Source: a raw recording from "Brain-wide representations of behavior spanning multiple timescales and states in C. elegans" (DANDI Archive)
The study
The authows image calcium in neurons across the head of freely crawling adult C. elegans while measuring locomotion and feeding, and ask how neurons represent behaviour, over which timescales, and how this depends on the animal's state.

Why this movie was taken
It is one of many such recordings, here spontaneous behaviour without a stimulus; the excerpt was not chosen for what it shows. Young adult, NeuroPAL strain SWF702. Spots are neuronal nuclei, not identified. Left: GCaMP (brighter with calcium) as recorded, turning with the head. Top right: the same, centred and rotated to hold the head roughly still. Bottom right: calcium-insensitive red nuclear markers, aligned alike; changes shared with this panel are motion or focus. 100 volumes (451-550 of 1600), about 0.6 s apart, 0 to 59.55 s; 0.36 µm per pixel. Maximum projection over depth, lightly smoothed, so nuclei at different depths overlap; fast movement smears them. Contrast is fixed within the movie; bleaching is uncorrected. Separately scored reversals: 1.8-3.0, 14.5-22.9, 26.5-28.3, 37.3-49.9 and 56.5-59.6 s; no pumping scored. Notes mention frequent ventral head bending and brief coiling at t~450 and ~500 (unit not given; possibly volumes).

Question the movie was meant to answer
Does GCaMP brightness in any head nuclei change over time independently of the red channel, and does any change relate to the direction of crawling?

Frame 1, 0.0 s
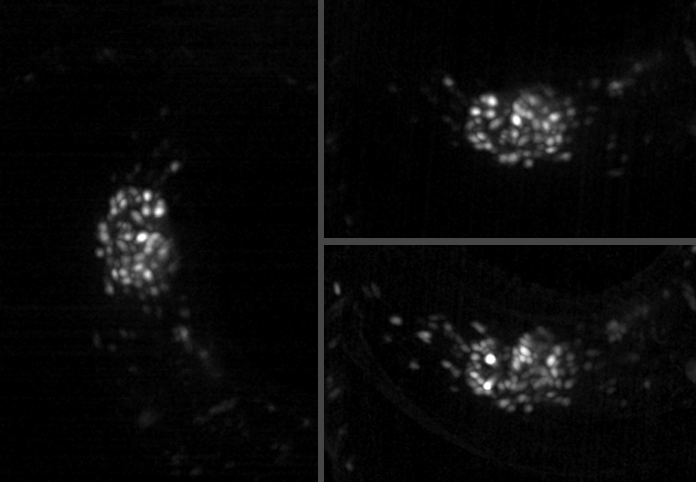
The crowded nuclei belong to the worm's head ganglia, packed around the nerve ring, the neuropil where sensory neurons, interneurons and motor neurons exchange signals. The sparser part of the cluster, with a few outlying nuclei, probably holds the anterior ganglion, and the gap beside it probably marks the nerve ring, whose processes carry no nuclear label.

In other work, neurons such as AVA, AIB and RIM belong to a backward circuit and AVB and PVC to a forward one, while RIV, RIB and RIA are linked to turns [PMC8439659]. Most of these neurons signal with graded potentials, and calcium entering through voltage-gated channels follows their depolarisation, reaching the nucleus with some delay. Nuclear GCaMP therefore reports activity smoothed over about a second or more. The recording asks which cells change calcium when the worm switches direction on its own.

The worm is now between scored reversals, almost stationary, 1.8 s before a brief reversal. It holds its body in a strong curve, and a faint strand of nuclei beyond the nose is probably its own body, which fits the noted coil at t~450 if that number counts volumes. Calcium signal is uneven among neurons: one mid-cluster nucleus and several near the anterior edge stand out, while the two brightest red-marker nuclei have no equally dominant GCaMP counterparts. Resting calcium, expression level and depth could all contribute, so one frame cannot show which neurons are active.

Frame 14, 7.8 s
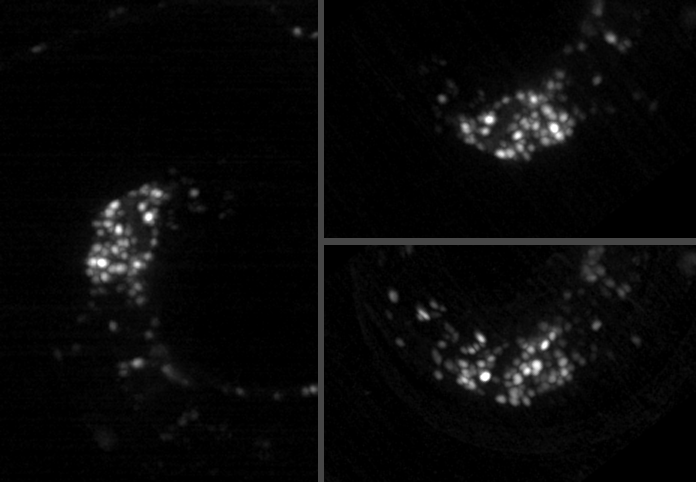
The worm has left its brief reversal and is bending its head deeply, probably with ventral body-wall muscle shortening along the concave side. The head straightens partly around the start of the scored reversal, then curls further after it ends; by 4.2 s the head and neck form a tight C, which they still hold at 7.8 s. Strands of nuclei from what is probably its own body arch beyond the head, so the worm is nearly coiled. A line of nuclei trailing behind the head along the inner curve is probably the ventral nerve cord, whose motor neurons drive body bending. Its position fits the noted ventral bias.

A short chain of nuclei just behind the nerve-ring gap brightens in GCaMP from the end of the reversal to a peak at 4.2-4.8 s, then loses roughly a third of that by 7.2 s. Red-marker signal there also rises a little on the way up but hardly changes on the way down, so the fall is probably calcium, and a delayed response to the short reversal is possible.

One nucleus in the posterior group, on the edge opposite the cord, brightens between 4.2 and 6.0 s and stays bright, while its red marker does not rise. Its calcium therefore probably climbs once backing has stopped.

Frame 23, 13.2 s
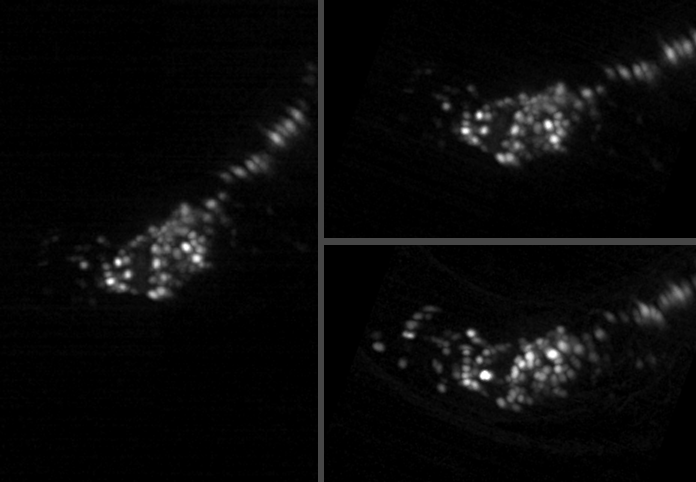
The worm unwinds its deep C-bend and swings the head toward the opposite side, probably by relaxing ventral muscle as dorsal muscle shortens. Head nuclei smear at 9.6 s during the fast swing; by 10.8 s a continuous row of nuclei trails behind the ganglia along what is now the outer curve. The row's change from inner to outer curve strengthens its reading as the ventral nerve cord.

At 11.4 s a thin strand of nuclei lies beside the head, at 12.0 s a multi-row cluster slides past, and by 12.6 s both are gone. This is probably the worm's tail leaving last, cord first and tail ganglia after, as expected when the worm crawls forward out of a coil. By 13.2 s the neck is straighter and the cord is sweeping sideways, 1.3 s before the next scored reversal.

In the posterior ganglia, two neighbouring nuclei stay bright in GCaMP as the head straightens, without equally dominant red counterparts. A passing depth effect is therefore unlikely, and sustained activity while the worm is not backing is possible, though a high resting signal also fits. The chain behind the nerve-ring gap is now dim. No neuron clearly changes calcium ahead of the coming reversal.

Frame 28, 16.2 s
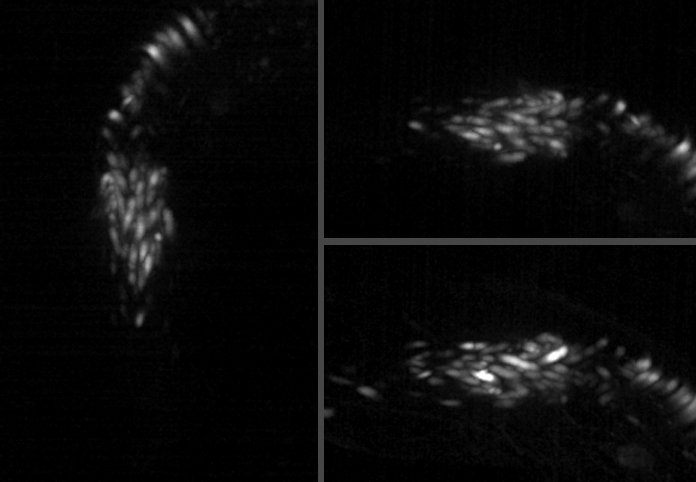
The worm begins its scored reversal at 14.5 s, and its neck curvature changes sign as it does so. Until 15.0 s the neck is bent with the presumed ventral cord on the inner side, and the head tip curls the same way. By 15.6 s the cord runs along the outer curve, so dorsal muscle there has probably taken over shortening from ventral muscle, while the tip is still curled ventrally. By 16.2 s the head is straighter and its nuclei are drawn out along the head-tail axis in both channels. This fits rapid sliding of the head along its own axis, as expected in backing up, although the smear itself cannot show direction.

The two bright posterior nuclei begin to dim after 14.4 s, by roughly a fifth to a third at 15.6 s, although one still stands out then. Head-wide GCaMP and red signal drop at the same time, so a calcium fall at reversal onset is possible but not yet separable from turning and depth. By 16.2 s smearing lowers peak brightness, so no reversal-linked rise can be judged yet.

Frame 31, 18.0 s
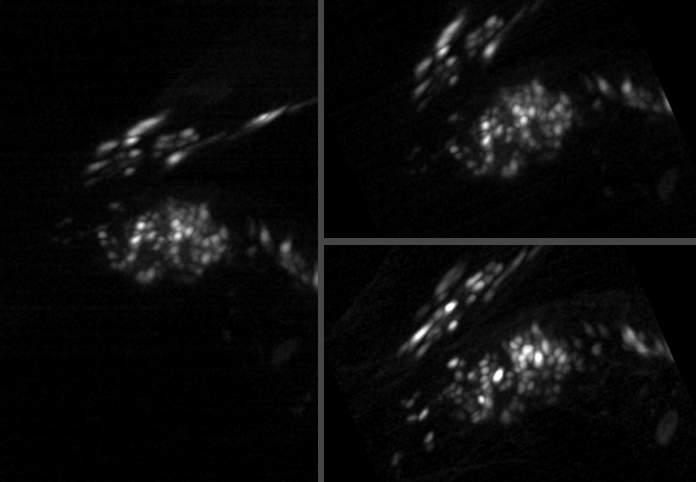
The worm keeps reversing, and its head is now drawn backward around the curve the neck held at 16.2 s. As the head follows, it turns by nearly a right angle, with the presumed ventral cord on the outer side through 17.4 s. This is what a dorsal bend travelling from body to head would produce, as backward waves do in other work.

A second stretch of body enters beside the head at 17.4 s and by 18.0 s slides past, a cluster of nuclei leading and a thin strand trailing. This is probably the worm's tail, its ganglia at the tip and the ventral cord behind. It is the reverse of the order in which the tail left at 12.0 s, and so fits tail-first travel in the scored reversal.

The slower-moving head nuclei sharpen, and the chain just behind the nerve-ring gap has brightened in GCaMP since 14.4 s, by about a third to two thirds, while the red markers at the same nuclei are unchanged. A calcium rise within about 3 s of reversal onset is therefore likely, as expected of reversal-active interneurons. The bright posterior pair no longer stands out at 17.4 s, which extends its dimming, although the turning head makes the match less certain.

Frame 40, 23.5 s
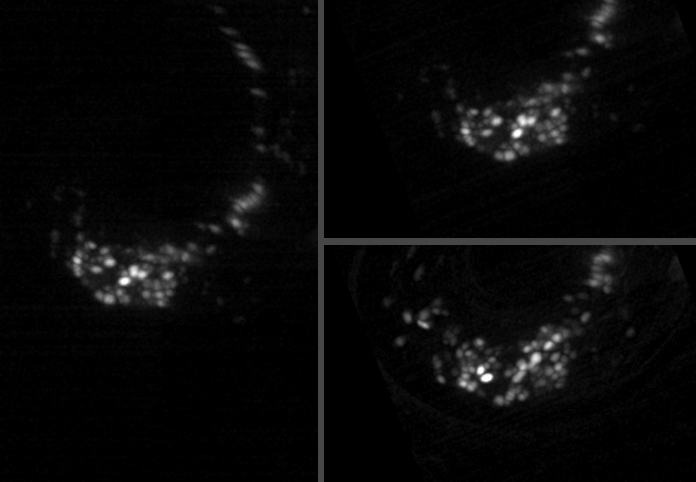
The worm finishes its long reversal and goes into a deep bend with the presumed ventral cord on the inner side. The suspected tail passes on out of view by 19.8 s, with its thin strand last, which supports tail-first travel. The head and neck are nearly straight by 20.5 s. By 21.7 s, while still reversing, the neck curves ventrally, and the head tip is also curled inward by 23.5 s, just after the reversal ends. Reversals often end in deep ventral turns in other work [PMC8439659], so this is probably ventral muscle shortening to reorient the next forward run.

The chain behind the nerve-ring gap, with the steady bright neuron beside it, keeps gaining GCaMP through the reversal and peaks around its end. By 22.9 s its members are about 1.6 to 2.2 times as bright as at reversal onset. The brightest red-marker nuclei lie farther forward, and most of the gain came while red at the chain was flat, so this is probably a calcium rise. Still being bright at 23.5 s fits AVA, whose calcium peaks around the end of backing and then decays slowly [PMC8439659], though these cells are not identified.

The posterior pair is dim from 19.8 s. A separate posterior neuron nearer the cord, with a stronger red marker, brightens moderately by 21.1 s and is already declining at 23.5 s.

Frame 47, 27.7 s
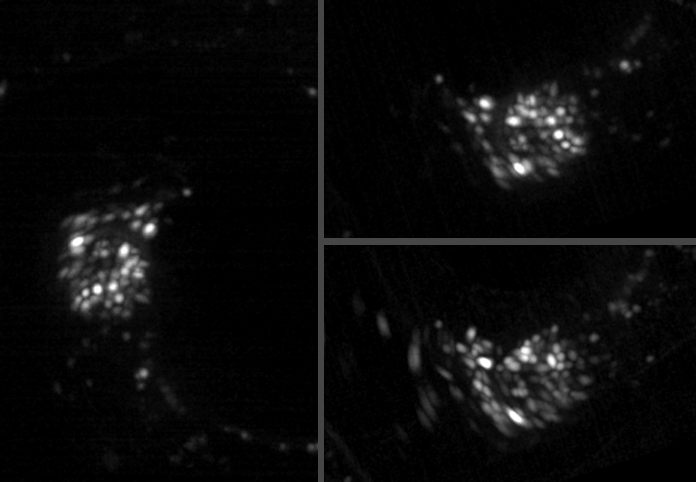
The worm deepens its ventral bend into a near-coil, probably through sustained shortening of ventral head and neck muscle, then starts a brief reversal. From 23.5 to 26.5 s the head turns through well over a right angle toward the presumed cord side. Strands of nuclei from what is probably its own body lie beyond the curled head by 26.5 s, fitting the noted coil if t~500 counts volumes (about 29 s). The head partly uncurls by 27.1 s, just after reversal onset, and its smeared nuclei at 27.7 s show it moving fast.

A few neurons at the outer edge of the posterior ganglia stand out in GCaMP by 26.5 s and remain bright at 27.7 s, without equally dominant red counterparts. They sit where the earlier posterior pair did, so the pair has probably regained calcium about 3.5 s after the long reversal ended, and this brief reversal does not dim it.

The chain behind the nerve-ring gap is still bright at 25.3 s but weaker by 26.5-27.1 s, while one neuron beside it stays prominent. The chain's calcium is therefore probably decaying slowly after the long reversal.

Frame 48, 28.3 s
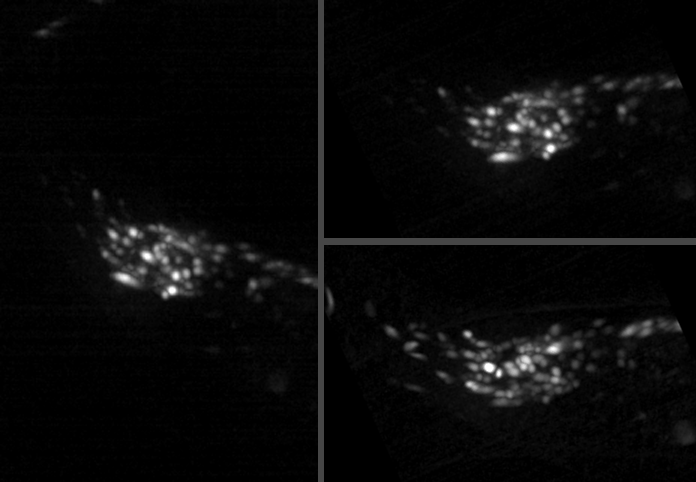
The worm opens its near-coil during the last 0.6 s of the brief reversal. Its head swings through most of a right angle, so the strongly bent neck is nearly straight by 28.3 s, with only the tip still angled toward the presumed ventral cord. Ventral muscle has probably relaxed while dorsal muscle shortens, and backing up may also pull the head into line with the body. The strands of its own body beyond the head have mostly left the view, as expected when a coil opens.

The cord nuclei become more conspicuous in both channels, so position or focus explains this better than motor neuron calcium. The posterior outer-edge pair keeps its high GCaMP through the swing, which argues against a brief posture artefact. The mid-cluster neuron beside the nerve-ring gap also stays bright, but the chain next to it has now lost most of its earlier signal while red there remains strong, so the slow decay that began after the long reversal has continued. One elongated nucleus opposite the cord stays bright in GCaMP while red prominence there falls; smearing and overlap prevent calling this a calcium rise.

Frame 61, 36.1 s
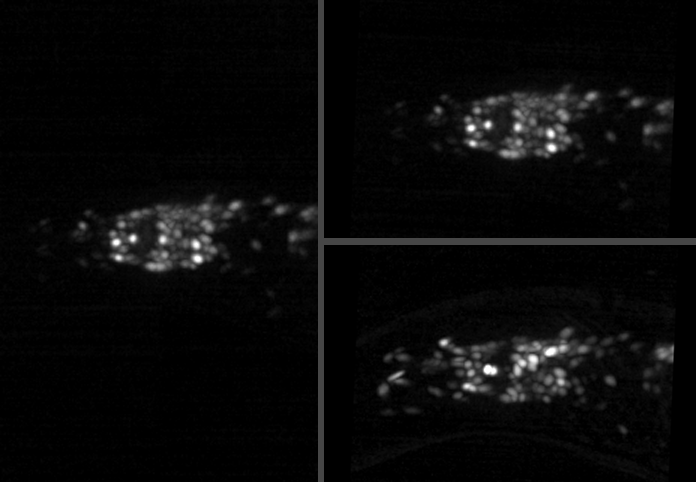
The worm is in the unscored stretch between reversals and crawls forward, swinging its head in alternating bends instead of holding a coil. The presumed cord lies on the outer curve at 32.5 s, as in a dorsal bend, then on the inner curve at 33.7-34.9 s as the head tip curls ventrally. By 36.1 s the head is nearly straight, 1.2 s before a long reversal. Dorsal and ventral muscles have probably been contracting in turn.

The posterior outer-edge pair stays bright in GCaMP through both bend directions, so it does not follow head bending. Having been dim in the long reversal and bright again before this run, it behaves like a forward-active pair. The chain behind the nerve-ring gap is dim throughout while its red markers stay strong, as expected of reversal-linked cells, but the single neuron beside it stays bright in forward crawling too.

The neuron at the edge opposite the cord is brightest at 29.5-30.7 s and also brighter at 33.7-34.9 s than at 32.5 or 36.1 s, so it may follow ventral bending. Its red marker varies with posture too, so depth or overlap could explain part of this.

A small anterior group stands out from 32.5 s, before the reversal, but one member coincides with the brightest red-marker nuclei, so a calcium rise is unproven.

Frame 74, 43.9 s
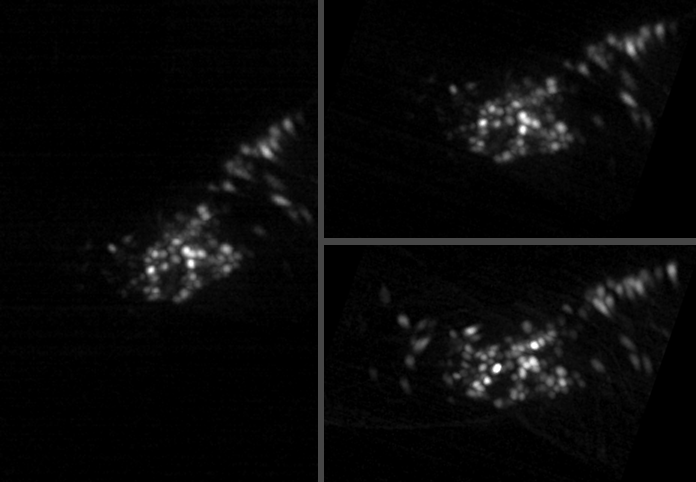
The worm is backing up in its long scored reversal, and neck bends continue to alternate. The presumed ventral cord lies on the inner curve at 38.5 s, the outer at 41.5 s and the inner again by 43.9 s, so ventral and dorsal muscles are probably shortening in turn over about 5 s.

The posterior outer-edge pair, still bright in GCaMP at 37.3 s, dims by 38.5-39.7 s, reaches about half its earlier level by 40-41 s and stays near its neighbours' level through 43.9 s, while nearby red nuclei remain visible. The fall crosses several posture changes and repeats the one in the 14.5 s reversal, so these are probably forward-active cells, inhibited during backing.

The chain just behind the nerve-ring gap starts to brighten by 37.9-38.5 s, climbs steadily and dominates GCaMP by 42.7-43.9 s, at about 1.5 to 2.2 times its level before the reversal. Red markers at the same nuclei are unchanged, which favours a calcium rise, perhaps in reversal-active interneurons, although their identities are open. Its gradual climb over several seconds resembles that in the 14.5 s reversal. A posterior neuron on the cord side of the pair also begins to brighten from about 42 s.

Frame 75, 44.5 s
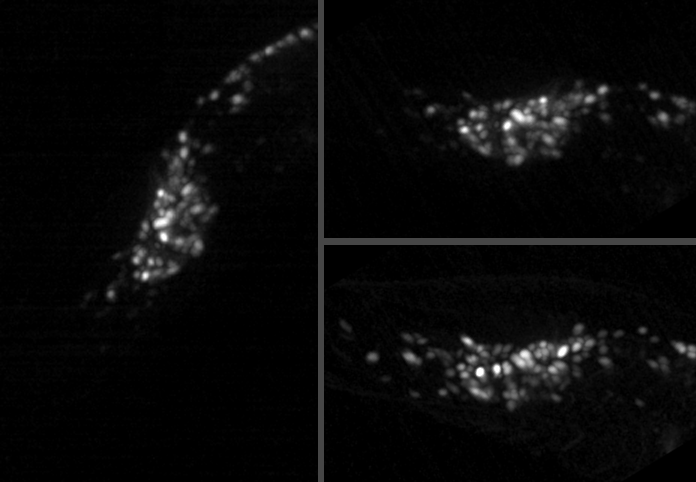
The worm keeps backing up and swaps its neck bend quickly: the presumed ventral cord lay on the inner curve at 43.9 s and runs along the outer curve by 44.5 s, while the head comes nearly into line with the neck. Dorsal neck muscle has probably taken over as ventral muscle relaxed. The cord nuclei were stretched across the cord's length at 43.9 s and are compact now, so the neck was sweeping sideways and has slowed. This flip took about 0.6 s, so the roughly 5 s alternation hides faster swings.

The group just behind the nerve-ring gap remains the brightest in GCaMP through this change of shape, which supports sustained calcium in probable reversal-active neurons. Some of its members lie over strong red nuclei, so overlap may contribute. The posterior outer-edge cells still do not dominate, consistent with their fall during reversal. A nucleus on the cord side looks brighter, but crowding makes a calcium rise uncertain.

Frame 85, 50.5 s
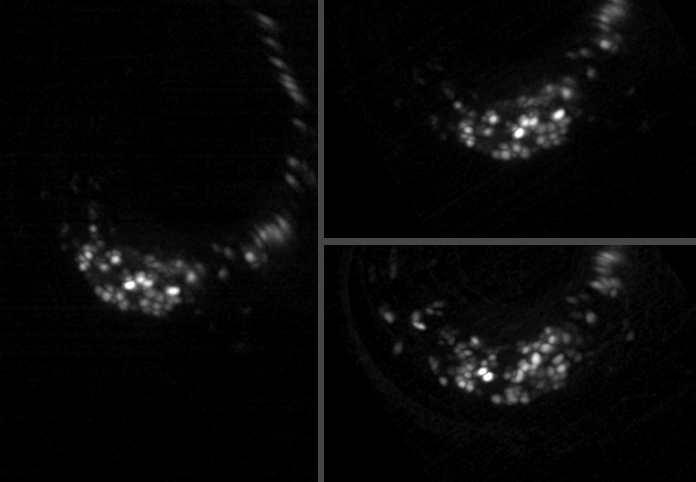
The worm ends its long reversal with a deep ventral bend, as it did after the 14.5 s reversal. Head nuclei drawn out along the body axis at 46.3 s fit fast backing, and the head is nearly straight at 47.5 s. The neck then bends toward the presumed ventral cord, which lies on the inner curve by 50.5 s, 0.6 s after the scored end. Ventral muscle probably began shortening before backing stopped. Smeared neck nuclei beside sharp head nuclei show the neck still sweeping.

One posterior neuron, already brightening at 44.5 s, stands out in GCaMP by 45.7-47.5 s and stays bright through the bend, while its red marker returns to its earlier level. A calcium rise is therefore likely, building through the reversal and before the deep bend. It lies nearer the cord than the forward-active pair and has a stronger red marker, so it is probably a different cell. It could help drive the turn, as RIV and SMDV do in other work [PMC13246447], or just build up during backing; a similarly placed cell also brightened before the turn of the 14.5 s reversal.

The chain behind the nerve-ring gap is brightest around 45-47 s and only slightly weaker at 50.5 s, so any post-reversal fall has yet to appear.

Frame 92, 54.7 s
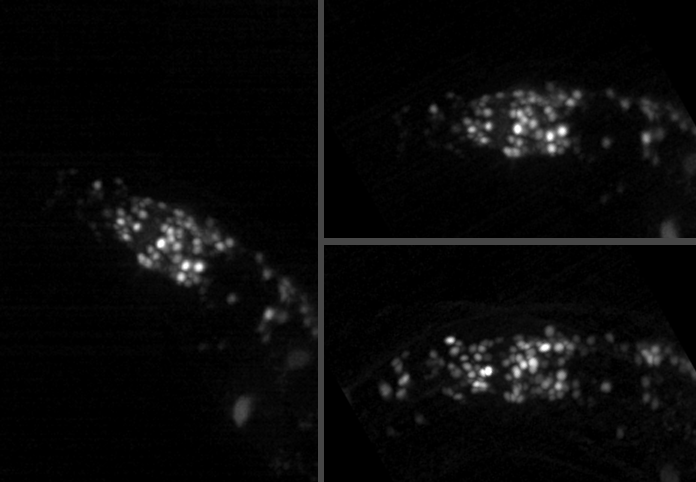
The worm comes out of its post-reversal ventral bend and swings into a mild dorsal one as it resumes forward crawling. The presumed ventral cord still lies on the inner curve at 53.5 s. The head and neck are nearly in line at 54.1 s, and the cord is on the outer curve by 54.7 s, so dorsal muscle has probably taken over from ventral. The head rocks on the way, with one fast swing smearing both channels at 51.7 s.

The chain behind the nerve-ring gap dims in GCaMP from about 53.5 s, leaving one strong neuron, while red nuclei there stay bright. This is the awaited fall, about 4 s after backing ended. The same delay followed the 14.5 s reversal, so slow decay after backing, as described for AVA [PMC8439659], is likelier than an effect of unbending alone.

At the posterior edge opposite the cord, both members of the original pair are bright again by 54.1-54.7 s, beside the still bright late-reversal neuron. Seeing all three at once shows that the late neuron is separate from the pair. The pair's return after backing repeats what it did after the 14.5 s reversal and supports forward activity.

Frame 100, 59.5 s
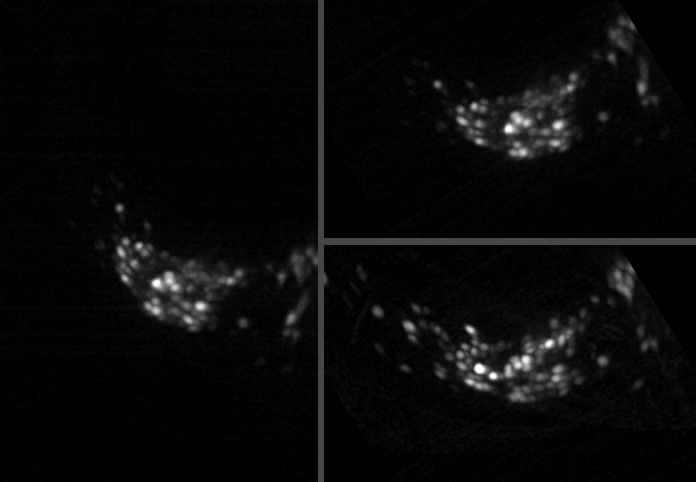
The worm deepens its dorsal bend, begins another reversal and is turning ventrally, still backing, as the recording stops. The presumed ventral cord lies on the outer curve at 55.3 s. Neck nuclei smear as reversal begins at 56.5 s, and the head is nearly straight by 57.1 s. Between 58.9 and 59.5 s the cord shifts to the inner curve, so ventral muscle has probably replaced dorsal muscle as the shortening side.

The posterior pair, bright in GCaMP at 55.3 s, starts to dim by 57.1 s and one member has clearly fallen by 57.7 s. This is the third fall of this kind at a reversal onset. The separate cord-side posterior neuron keeps most of its signal and so stands out again by 59.5 s, more by its neighbours' dimming than by a new rise.

Behind the nerve-ring gap, one neuron stays bright throughout, while the chain beside it brightens from 57.7 s to 59.5 s. This is another rise during backing and supports reversal-related calcium, but it is smaller than in the long reversals, and strong red nuclei and bending leave overlap possible.

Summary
The worm's head ganglia sense, decide and drive muscle through a shared neuropil, the nerve ring. The worm alternated unscored, probably mostly forward, crawling with five scored reversals. Its head and neck bent in alternation, presumably by dorsal and ventral muscles shortening in turn, with the presumed ventral cord moving between the outer and inner curve. It held a near-coil at 4.2-7.8 s, left it forward with its probable tail passing last at 12.0 s, backed up at 14.5-22.9 s with the tail passing the head first, and coiled nearly closed again by 26.5 s before opening at 28.3 s. Ventral bends began near the ends of both long reversals and were deep by 23.5 and 50.5 s.

Calcium differed among neurons. In both long reversals a posterior pair dimmed, a chain just behind the nerve-ring gap brightened gradually, and a third posterior neuron brightened, more strongly in the second. After each, the chain faded and the pair recovered over about 4 s. The last reversal began the same sequence.

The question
The movie answers this largely. Some head neurons change GCaMP independently of the red markers, in relation to crawling direction. The chain rose about 1.5- to 2.2-fold between 36.7 and 42.7 s with unchanged red, and by a similar amount from 14.4 to 22.9 s. It began to rise within about 3 s of onset and faded by 28.3 and 54.7 s. The pair fell by about half in both long reversals and was bright in forward crawling, including 28.3-36.1 s, through both dorsal and ventral bends. Another worm of the dataset shows the same two kinds of change around its 14.4-24.7 s reversal. The brief reversals are less clear: the chain peaked about 1-2 s after the first, and neither the pair nor the chain followed the 26.5 s one. Projection overlap, display clipping of the brightest nuclei and the lack of identities still prevent naming any cell or giving its full response size.

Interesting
1. One neuron just behind the nerve-ring gap looks bright at 0, 28.3, 44.5 and 59.5 s, across directions and postures, while the chain beside it changes. It may be tonically active or simply express more GCaMP, and its signal often sits near the display ceiling, which would hide modulation. I am fairly sure it is one cell. NeuroPAL identification, a calcium-insensitive GFP control and silencing would test this.

2. A posterior neuron brightens through backing and before the ventral turn (21.1 and 47.5 s). It is separate from the forward-active pair, because all three are bright together at 54.7 s. It could help produce the turn or only accumulate calcium during backing. My confidence that it is separate is good, and low for a turning role. Tracking identified nuclei across many turns, then inhibiting this cell, would show whether it helps turning.

3. The chain stays bright about 4 s after backing ends, after both long reversals. This is longer than a second or so of sensor delay, but AVA is known to peak around the end of backing and then decay slowly [PMC8439659], so a slow interneuron is a simple explanation. It could also follow the ventral turn, which came after both. Comparing decay after reversals with and without turns, alongside voltage imaging, would separate these.

